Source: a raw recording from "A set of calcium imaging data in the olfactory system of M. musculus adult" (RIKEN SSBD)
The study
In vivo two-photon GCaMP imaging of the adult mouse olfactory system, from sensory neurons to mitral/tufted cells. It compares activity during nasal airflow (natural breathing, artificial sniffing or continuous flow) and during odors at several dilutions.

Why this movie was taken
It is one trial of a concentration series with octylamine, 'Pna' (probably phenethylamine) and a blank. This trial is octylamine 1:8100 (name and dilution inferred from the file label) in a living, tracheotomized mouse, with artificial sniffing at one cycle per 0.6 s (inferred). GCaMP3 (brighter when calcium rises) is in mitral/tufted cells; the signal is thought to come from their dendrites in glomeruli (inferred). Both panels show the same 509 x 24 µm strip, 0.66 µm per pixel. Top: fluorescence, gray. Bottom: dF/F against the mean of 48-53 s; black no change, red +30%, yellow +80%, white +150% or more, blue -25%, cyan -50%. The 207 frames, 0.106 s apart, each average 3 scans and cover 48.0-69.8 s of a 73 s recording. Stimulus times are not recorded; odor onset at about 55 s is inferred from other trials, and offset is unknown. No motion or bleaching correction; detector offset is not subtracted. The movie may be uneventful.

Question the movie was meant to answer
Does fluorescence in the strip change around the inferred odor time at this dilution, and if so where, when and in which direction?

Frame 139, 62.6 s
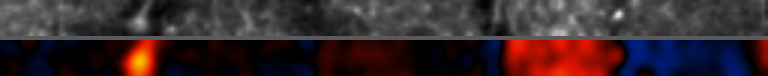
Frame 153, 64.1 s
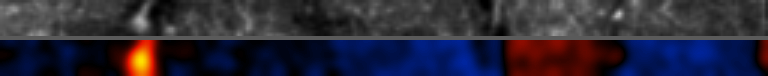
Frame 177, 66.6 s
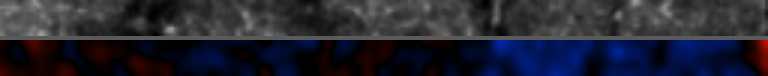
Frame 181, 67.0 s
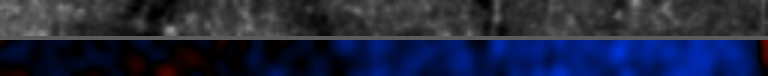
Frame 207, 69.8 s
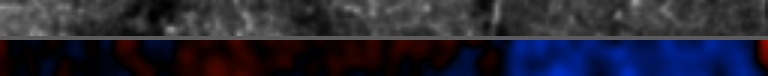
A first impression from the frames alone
A formerly excited glomerulus stays below baseline and almost loses its airflow rhythm between neighbours that keep theirs. Seen: from about 65 s the neighbour settles 5-14% low with sniff swings near 1% (notes), a quarter or less of their pre-odor size. The right-end tufts are also low but still cycle, and the mid-strip recovers to peaks of 10-14%. The depression ends sharply at the bright process and has no sign of recovery by 69.8 s. Inference: depression level and sniff coupling are separable. Lost coupling suggests that airflow-evoked sensory input has failed or is shunted, for example by adapted sensory neurons or presynaptic inhibition, whereas the right-end glomerulus may be offset by tonic inhibition while its input continues. Reduced texture there leaves a local focal change possible.

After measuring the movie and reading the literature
After odor, one glomerulus goes quiet to airflow
In one of five recordings, after a strong response to dilute octylamine, one patch of smell-processing nerve endings fell below its resting brightness and almost stopped pulsing with each artificial sniff for about four seconds, while its neighbors kept pulsing.

Mitral and tufted cells in this strip pulse with every artificial sniff before any odor. Octylamine 1:8100 strongly excites two adjacent glomeruli at the right; the question is what is left in the first, G, afterwards.

Three limits come first. The sustained event is in 1 of 5 trials of one mouse. No test of its cause can be run on these files. The likely source paper could not be opened.

The observation holds. G settles about 12% below baseline on the color scale and its sniff-locked amplitude falls from 3.7% to 0.66%. In the gray panel the late/pre ratio is 0.16 (CI 0.04-0.39), against 0.63 in the co-excited right end and 0.97-1.15 elsewhere. The silent zone has sharp borders, and drift or clipping does not account for it. Averaging three scans, blurring and display scaling act alike on all patches, so they could not silence only G; the gray scale inflates depth, not ratios. The excerpt ends at 69.8 s, so duration is unknown.

The first reader argued that depression and sniff coupling are separable. Two other patches argue otherwise: their amplitude shrinks in proportion to their mean (r=0.96 and 0.98) until each is flat at its own floor. Late G looks the same, lying at the level of the right end's troughs without the peaks. I therefore favor one event, transients that stop and calcium that decays, at about 0.6. Several measurements limit this. G's own line is an extrapolation, with predicted amplitude -5.9 to 3.9. G was already flat at -14%, before reaching its floor. In Pna 1:900 it was briefly flat at +8%. The right end follows no single line. The reader's idea keeps about 0.25.

The sequence is informative. At 62-65 s G pulses about 127 degrees off its airflow phase, as in Pna 1:900 and octylamine 1:900, which suggests residual odor drive (inference). The first loss falls where that drive fades, so partial cancellation is likely there. In Pna 1:900 the airflow rhythm then returns to 0.80; here it does not within four seconds, apart from a small rise in the last two frames. Of six odor excitations with a recorded end, four show a brief dip below 20% and only this one stays there. The blank never does, though it is not inert.

Mitral/tufted suppression usually accompanies reduced glutamate (PMC8059884), which favors lost sensory drive, but inhibition or intrinsic adaptation would look alike. Suppression after odor excitation is known (PMC13066794); the glomerulus-specific loss of airflow rhythm was not found in the passages read. Sensory-terminal imaging in longer, repeated trials would decide.

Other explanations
1. Depression and sniff coupling are separate processes (first reader). For: the right end keeps amplitude about 8 at -21% here but 5.4 at -20% in octylamine 1:900 and 3.5 at -18% in 1:300; it keeps 0.63 of its rhythm at nearly G's depression; G loses rhythm at +8% in Pna 1:900 and at -14% here. Against: patches have different floors, the compared windows differ in time after odor, and mid-left and mid-strip show one tight line. About 0.25.

2. Residual odor drive at a shifted phase cancels the airflow rhythm. For: G pulses about 127 degrees off at 62-65 s, and both short losses in G (65.9 s here, 66.2 s in Pna 1:900) fall where its phase crosses over. Against: after 66.5 s the mean is far below baseline and both components are absent. Likely contributes to the first loss; about 0.1 for the later period.

3. Focus or local movement. Against: stable registration, preserved pattern, sharp borders, neighbors unchanged. No reference label, so not fully excluded. About 0.05.

4. Bleaching or indicator loss. Against: rhythm fell 84% but level only about 12%; G has its rhythm in the other trials. About 0.03.

5. Chance run of sniff skips. The lowest odor-free 2.4 s amplitude in any trial is 4.96 against about 1 here. About 0.04.

These overlap, so the numbers need not add to 1.

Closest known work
NEAREST: PMC13066794 (passages read): glomerular mitral/tufted calcium imaging in awake mice; OFF responses are anticorrelated with ON responses and last for seconds, with suppression of glomeruli after odor offset. Same: suppression of a mitral/tufted glomerulus after excitation. Left as new: the near loss of the airflow rhythm in one glomerulus while an adjacent co-excited one keeps about 60%, here in one trial of one tracheotomized mouse.

PMC8059884 (passages read): glutamate and calcium imaging; mitral/tufted suppression usually accompanies reduced glutamate. Same: supports lost drive. Different: suppression scored from odor onset to 0.5 s after offset.

PMC6597857 (passages read): artificial inhalation at 0.25 Hz; small transients just after odor are attributed to incomplete clearance, as the late odor-phase pulses here may be. No post-odor loss of clean-air rhythm in the passages read.

PMC7378796 (passages read): sniff-locking in GCaMP signals of sensory and output neurons; no such loss in the passages read.

PMC13116878 (passages read): basal glomerular activity depends partly on airflow.

PMC3432043 (passages read): respiration-related firing is mainly afferent-driven; weakly favors input loss.

PMC4672005 (keyword passages): nothing relevant found. PMC3761593 (odor afterimage): not available.

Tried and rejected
A fifth movie (trial 5) is not in the list. Drift, duplicate frames, black clipping and loss of texture do not explain the loss. Global loss of sniffing rejected: all other patches cycle. Leakage into the right end from one edge rejected: every 20 px strip from x=620 keeps 6.8-8.9. Gray-panel percentages were first taken as true dF/F, then found inflated about 2.3-fold. My first claim that G's own level-amplitude line predicts its silence was withdrawn as a test: it is an extrapolation with a trial bootstrap of -5.9 to 3.9. The blank is not inert: the mid-strip falls about 20% and G rises at 55-61 s, so it is an imperfect no-stimulus control.

